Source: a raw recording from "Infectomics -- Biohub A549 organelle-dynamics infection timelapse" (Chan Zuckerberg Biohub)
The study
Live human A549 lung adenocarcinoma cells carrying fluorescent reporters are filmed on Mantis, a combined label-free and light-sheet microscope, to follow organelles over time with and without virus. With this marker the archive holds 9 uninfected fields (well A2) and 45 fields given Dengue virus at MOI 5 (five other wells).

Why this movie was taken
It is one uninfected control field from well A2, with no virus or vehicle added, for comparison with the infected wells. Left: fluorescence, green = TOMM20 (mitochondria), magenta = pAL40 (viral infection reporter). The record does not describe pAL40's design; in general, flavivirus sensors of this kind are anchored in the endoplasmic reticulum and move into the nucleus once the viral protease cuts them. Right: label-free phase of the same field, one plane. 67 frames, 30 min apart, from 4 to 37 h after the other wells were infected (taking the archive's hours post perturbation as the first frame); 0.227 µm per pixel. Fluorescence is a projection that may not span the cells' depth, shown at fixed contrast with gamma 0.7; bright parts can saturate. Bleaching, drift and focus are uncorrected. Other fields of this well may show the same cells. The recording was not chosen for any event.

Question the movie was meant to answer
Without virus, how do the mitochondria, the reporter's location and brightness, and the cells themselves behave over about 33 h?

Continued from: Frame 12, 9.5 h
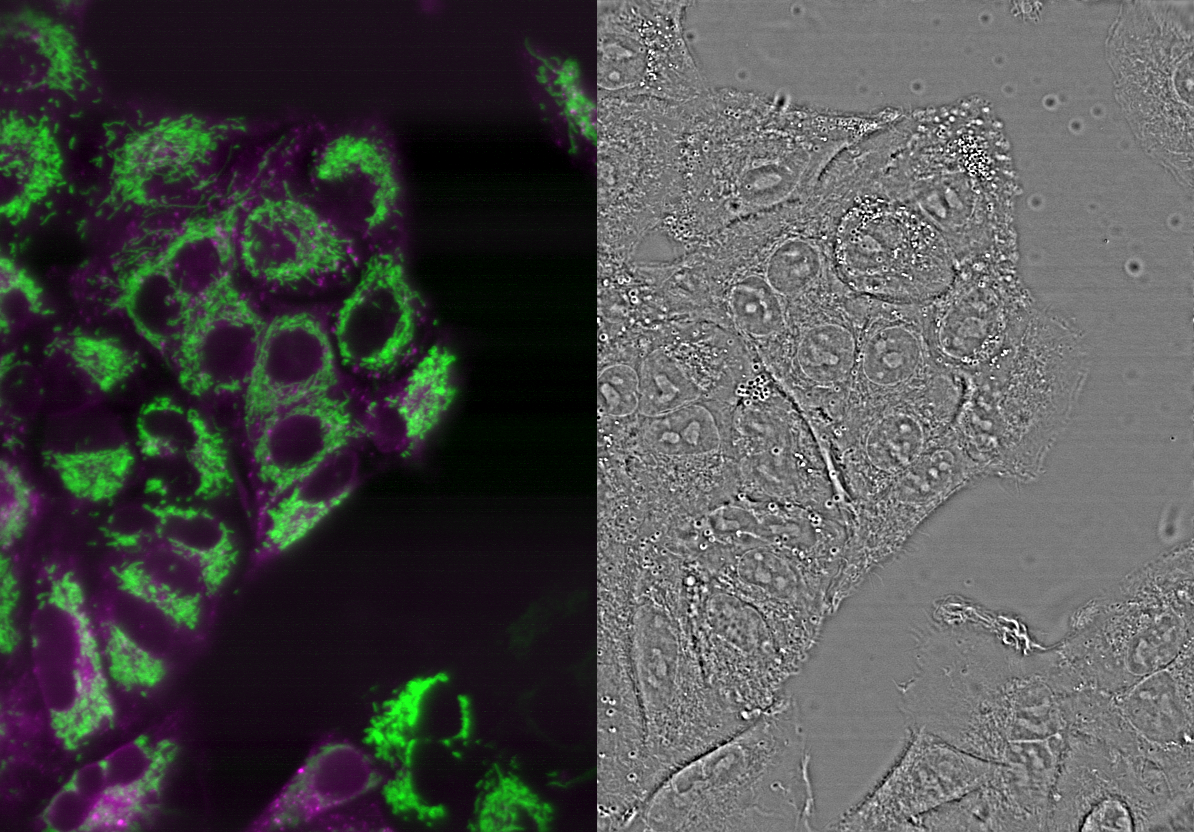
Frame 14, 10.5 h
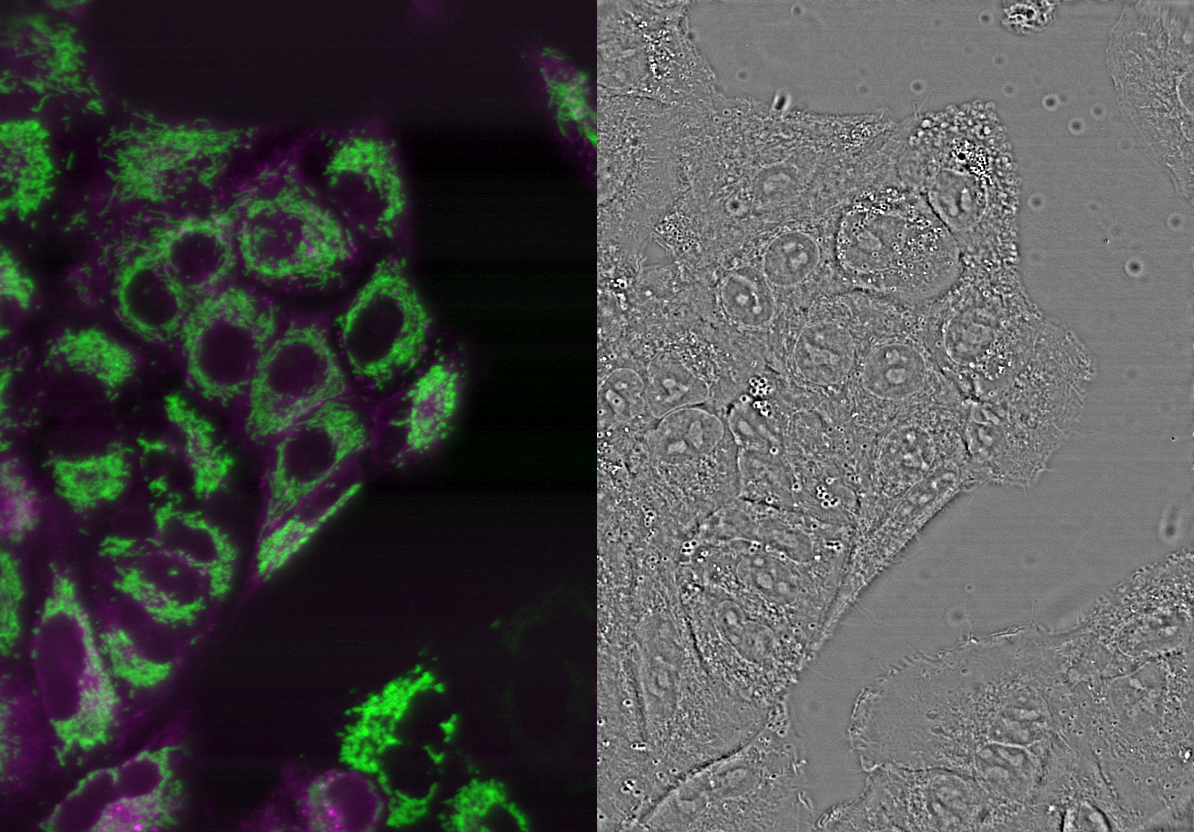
The neighbouring island has changed from folding its edge to spreading it. The post-mitotic cell's large folded ruffle was gone by 10.0 h, and by 10.5 h a broad, fringed lamella has advanced toward the main island. This suggests that protrusion is now better anchored by adhesions. Its mitochondria have loosened toward that front, while the two nuclei remain side by side. The pAL40-bright cell has again withdrawn its tapered process and keeps a reporter-poor nucleus.

In the main island, the daughter along the lower edge is stretching parallel to the margin: its mitochondrial clump has become a narrow strip along the straightened border. Tension along that edge, perhaps from a contractile actin cable, would explain this, as would crowding from behind. The internal gap is no longer visible and has probably been covered by thin lamellae, so its persistence was only temporary. The long central arc and the upper-left border have also faded, while the upper-left cell has spread its mitochondria more widely, consistent with flattening.

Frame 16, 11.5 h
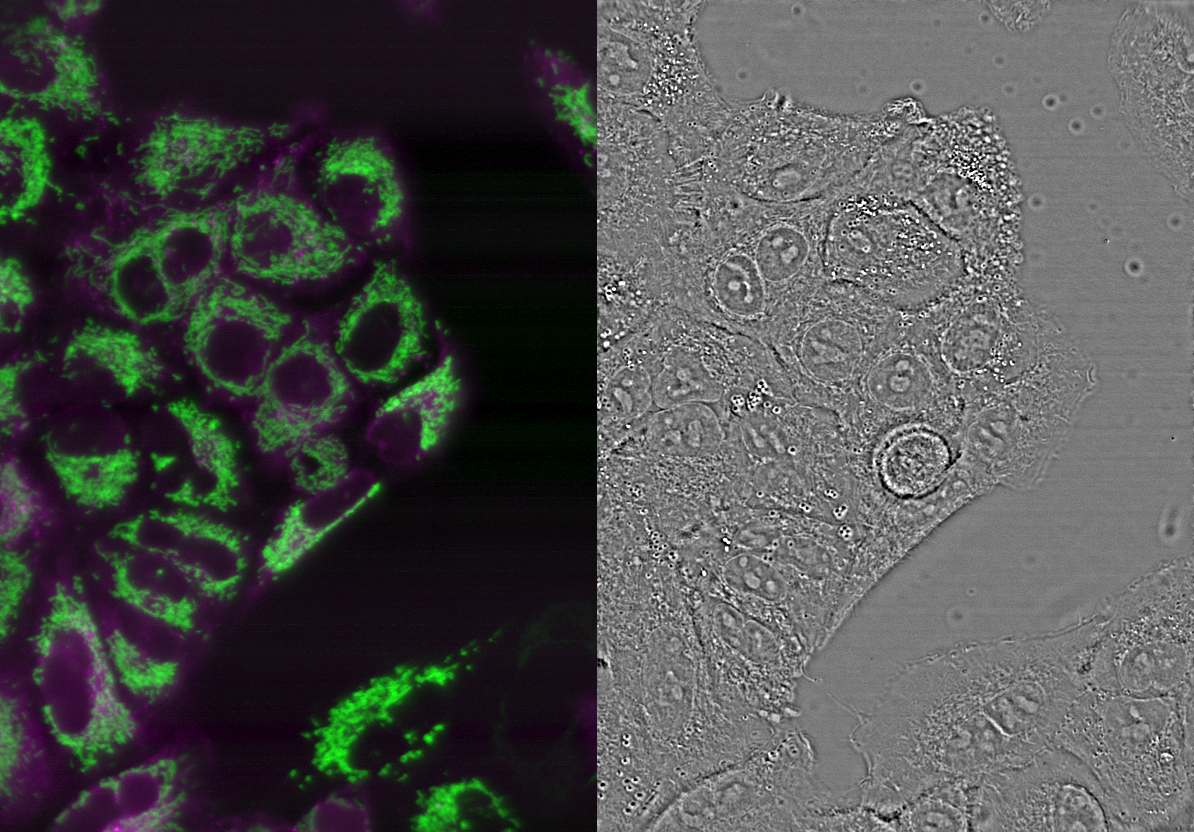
The cell wedged behind the two right-lobe daughters has rounded up, probably to enter mitosis. At 11.0 h it was still flat with threaded mitochondria, although sharp borders had appeared along its flanks, perhaps as it began to pull in. By 11.5 h it is a compact sphere with a thick phase rim and no blebs, its mitochondria drawn into a small ring around an off-centre clear patch that could be nucleus or spindle region. Extrusion or early death remains possible until it divides or respreads.

Its neighbours have filled in around it: the lower-edge daughter's nucleus now bulges inward, with most mitochondria packed at one end. pAL40 is not enriched in either daughter's nucleus.

The two islands have made their first contact within the field. At 11.0 h a smooth margin of the neighbouring island reached the lowest cell of the main island, and at 11.5 h the cells still abut there, closing the lower end of the open channel. Higher up, part of the advancing lamella has pulled back, leaving a thin tether, and its mitochondria have stretched along the cell's long axis, so spreading was not sustained along the whole front. The upper-left cell has contracted again, leaving parallel strands at its outer contact, probably retraction fibres.

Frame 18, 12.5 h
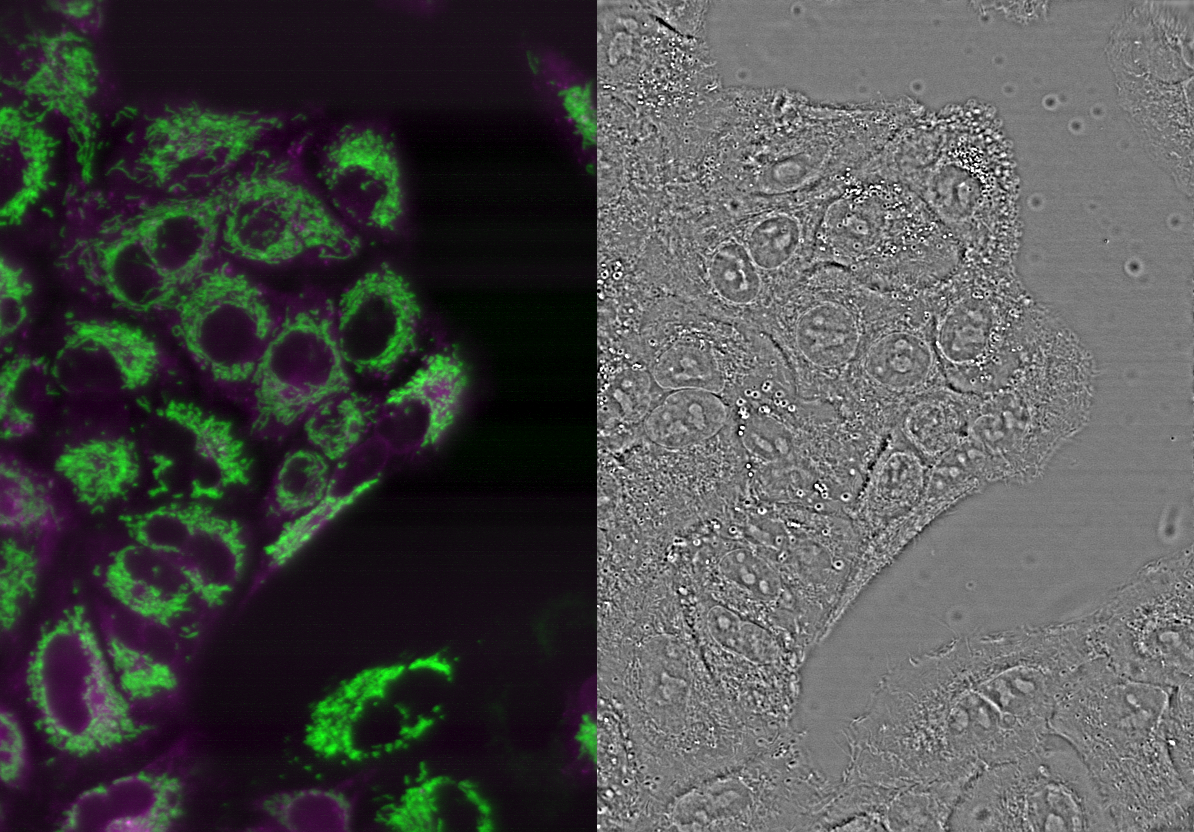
The wedged cell's rounding was mitosis, not extrusion or early death. By 12.0 h it had become two touching daughters with thick phase rims, each with its own small ring of mitochondria, and by 12.5 h both have flattened, with clear nuclei and nucleoli. Anaphase and cytokinesis again fell within 30 min. The daughters lie roughly parallel to the nearby free edge, so the spindle may have followed tension or the space left by neighbours. TOMM20 shows short, loosening networks around both nuclei, and pAL40 is not enriched in either, matching the earlier division.

The right-lobe daughter has rounded its lamella into a broader fan, while the lower-edge daughter still keeps its mitochondria in a narrow strip along the taut border. The granule-rich cell has partly lost its sharp outline, and its mitochondria trail toward one end, again showing reversible rearrangement. In the neighbouring island, the tether is gone and the binucleate-looking cell's mitochondria have become a denser, curved band around a nuclear space.

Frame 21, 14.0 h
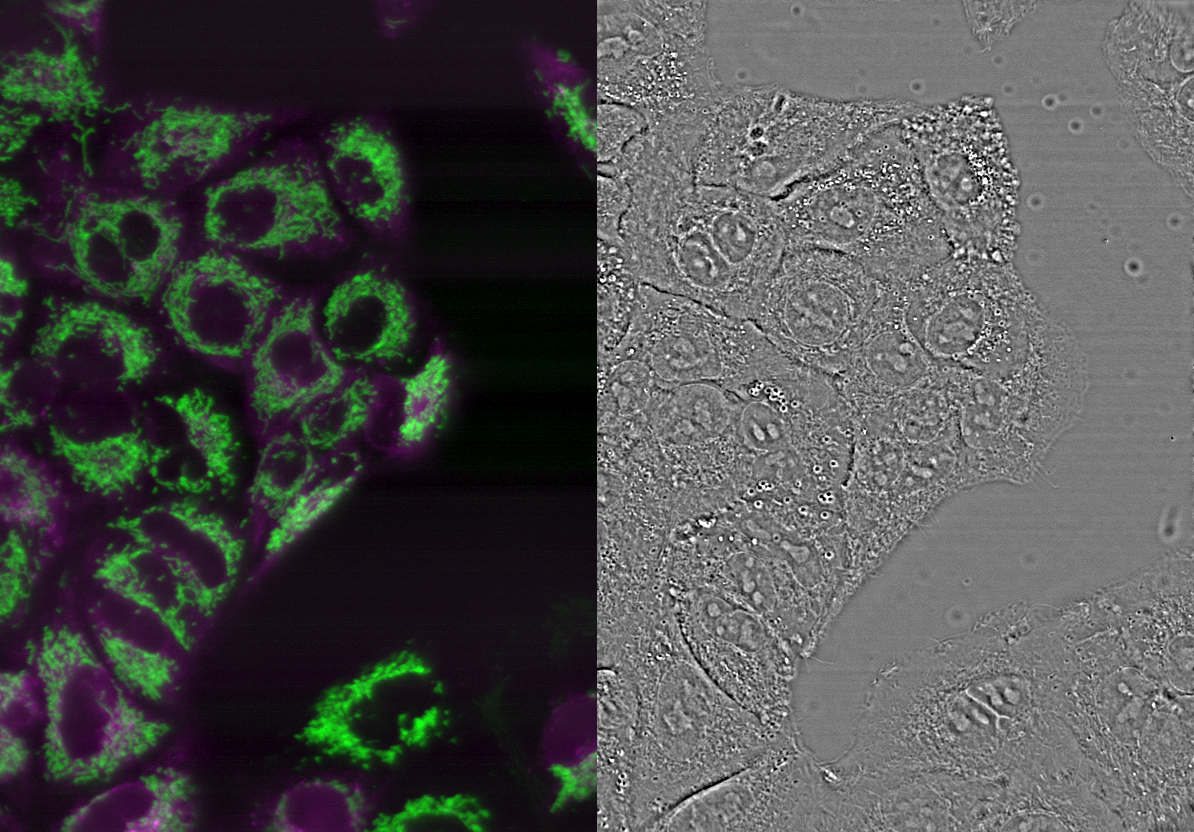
Mitosis continues without virus: a cell at the edge of the field, beside the upper-left cell, rounded at 13.5 h with a thick phase rim and short, scattered mitochondria. By 14.0 h the rim is gone and two smaller mitochondrial groups lie either side of a new border, so it has probably divided, although the frame cuts it off.

The formerly wedged cell's daughters are returning to interphase, their mitochondrial rings loosening into threads around flat nuclei. The right-lobe daughter has drawn its mitochondria into a compact clump on the open side, while its lower corner keeps fine strands, probably retraction fibres. The lower-edge daughter's strip has widened, suggesting that tension or crowding there has eased.

Contacts have sharpened from 13.5 h, first along the upper-left cell and then across the sheet, consistent with renewed tension or overlap. A central cell's two nuclei have moved closer within one outline and a tighter mitochondrial cage, favouring a binucleate cell over two abutting sisters. pAL40 shows no clear nuclear enrichment in the main island.

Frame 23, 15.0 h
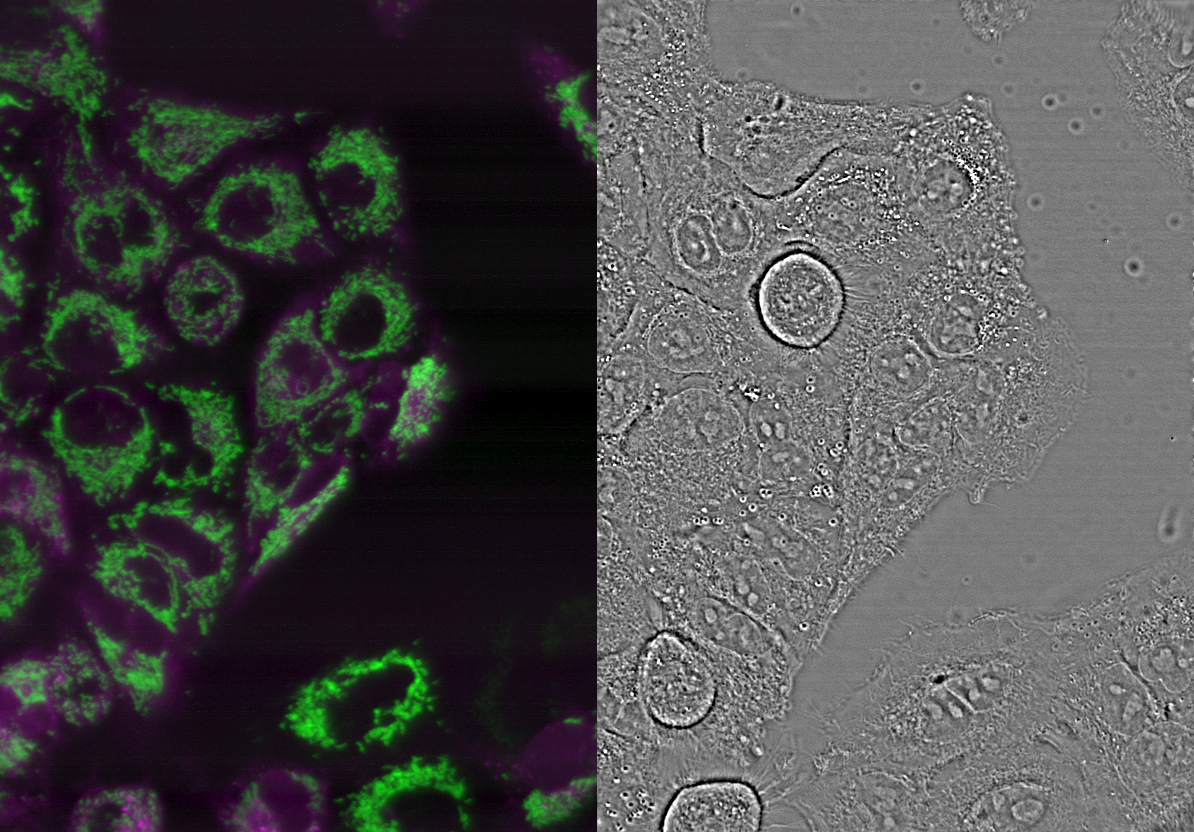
Three more cells of the main island have entered mitosis together: one below the binucleate-looking cell, one low in the sheet and one cut off by the frame. All were still spread at 14.5 h, but by 15.0 h they are compact, bleb-free bodies with thick phase rims, and fine retraction fibres radiate from them. Their fate will test this reading. Rounding was preceded in the upper one by short dark borders, perhaps contacts pulling in, and in the low one by pAL40 strands across the nuclear region, possibly envelope folding or early breakdown rather than sensor cleavage. In both, the mitochondrial networks have become short rods scattered through the body. With so few cells, the coincidence may be chance, but it shows that clustered rounding occurs without virus.

Interphase neighbours keep threaded mitochondria and reporter-poor nuclei. The paired nuclei still share one outline, supporting a binucleate cell. The granule-rich cell at the upper corner has flattened its beaded margin.

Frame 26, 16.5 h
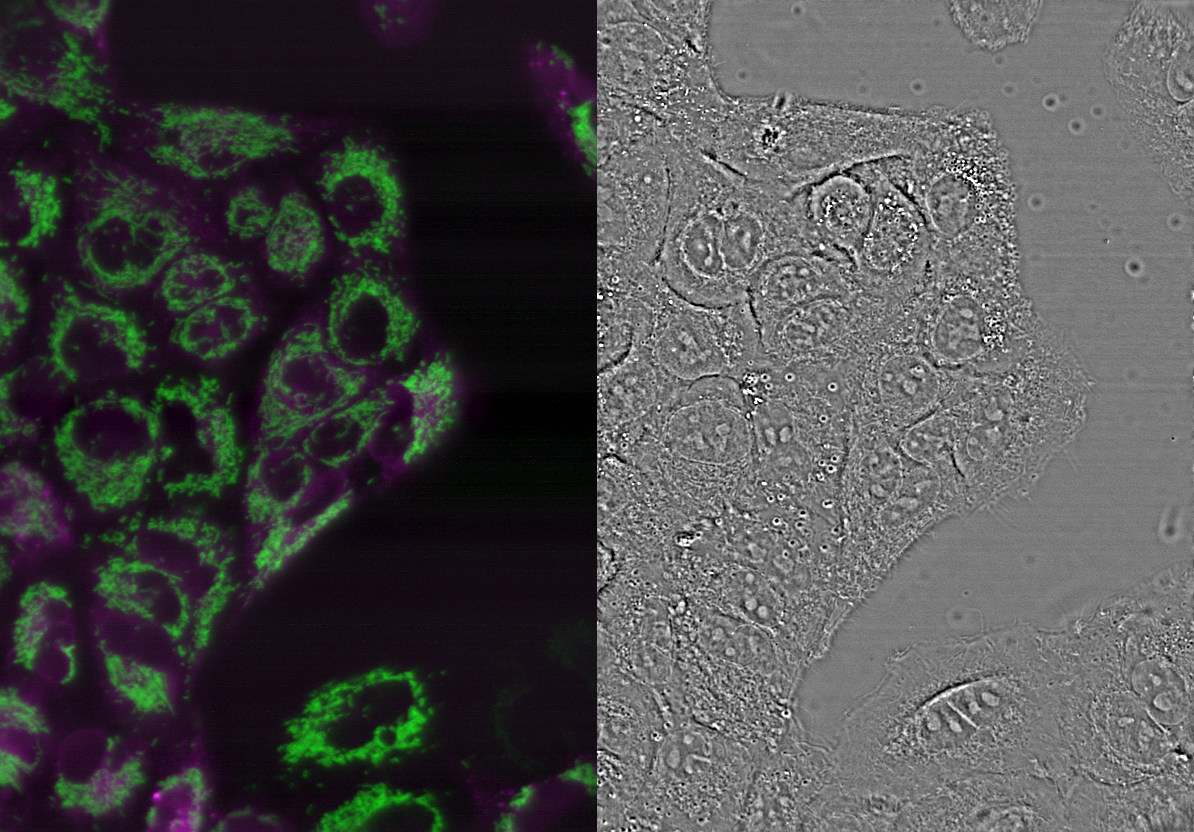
The rounding at 15.0 h was mitosis in at least two of the three cells. By 15.5 h the cell below the binucleate-looking one and the one low in the sheet had each become two. By 16.5 h the first pair have flat nuclei ringed by short TOMM20 networks, while the low pair have separated, their mitochondria massed to one side. The third has flattened, but the frame edge hides whether it divided.

Meanwhile the cell just above the first pair rounded at 15.5 h and was two cells by 16.0 h. Its daughters are respreading unequally: one stays compact, with a smaller mitochondrial group, beside a larger, granular sister. This may be unequal partitioning, or just mitochondria outside the projection. Sharp borders around them suggest that crowding slows respreading.

pAL40 shows no clear nuclear enrichment in the new daughters, so the earlier nuclear-region strands were transient and consistent with mitosis. The paired nuclei remain within one cage, undivided, while the right-lobe lamella has been pulled to a point.

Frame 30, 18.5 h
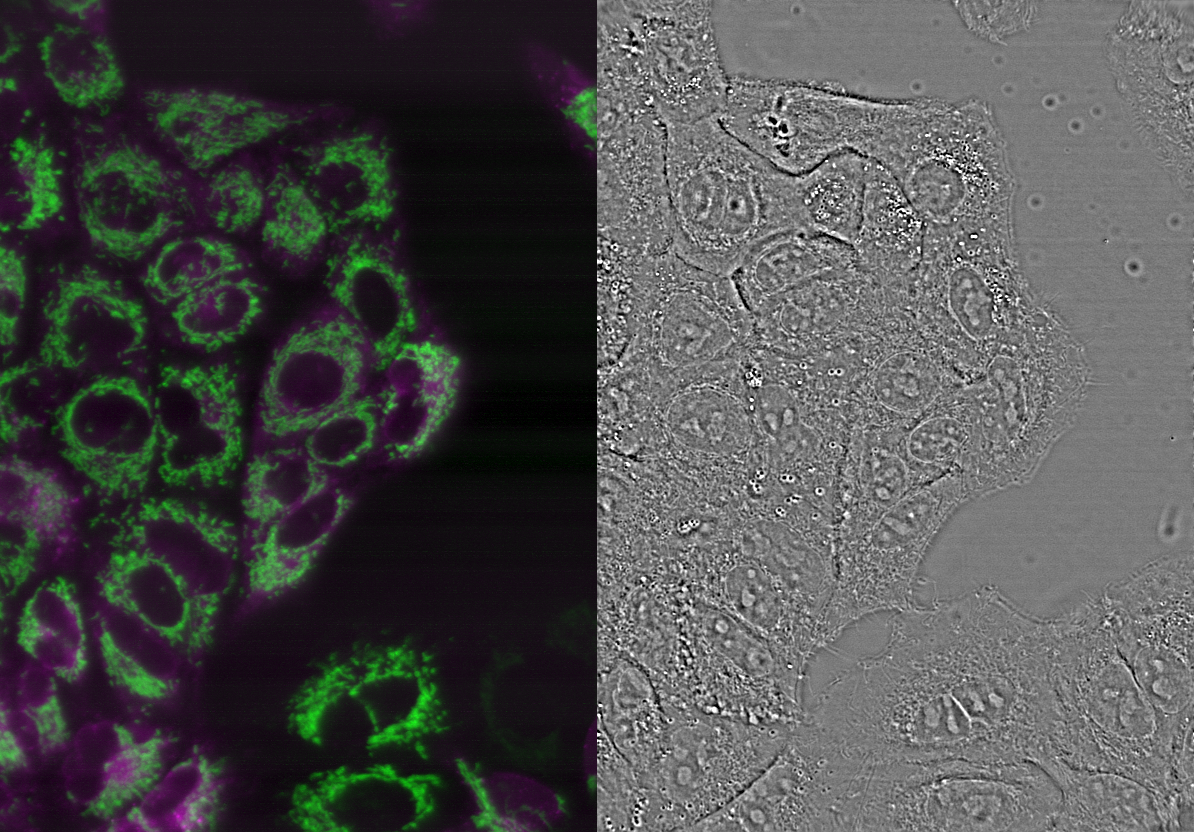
The two islands are zipping together. They already touched lower down; now a second contact forms above it and traps the substrate between. The neighbouring island's lamella stayed broad at 17.0 h, threw up a tall folded ruffle by 17.5 h, and by 18.0 h met the main island's margin higher up, where a second ruffle lay near the junction. By 18.5 h both ruffles were gone and the sheets enclosed a small pocket of open substrate. The loss of ruffling after contact resembles contact inhibition of protrusion, but ruffles here come and go anyway.

The lower-edge daughter has pushed its own margin toward the gap, while its mitochondrial strip opened into a cage around the nucleus, suggesting that edge tension or crowding has eased.

The neighbouring cell with two nuclear lobes now has a thin mitochondrial thread between them inside one shared cage. This favours a binucleate cell or a deeply folded nucleus over two sisters.

Cells cut off at the upper corner and in the neighbouring island had rounded by 17.5 h and later flattened, so mitosis is probable. The compact sister's mitochondria have loosened. In a pAL40-bright cell at the border of the neighbouring island, an even, weak signal fills the nuclear outline. It stays below the perinuclear reporter, so it is not nuclear enrichment of the kind expected from cleavage.

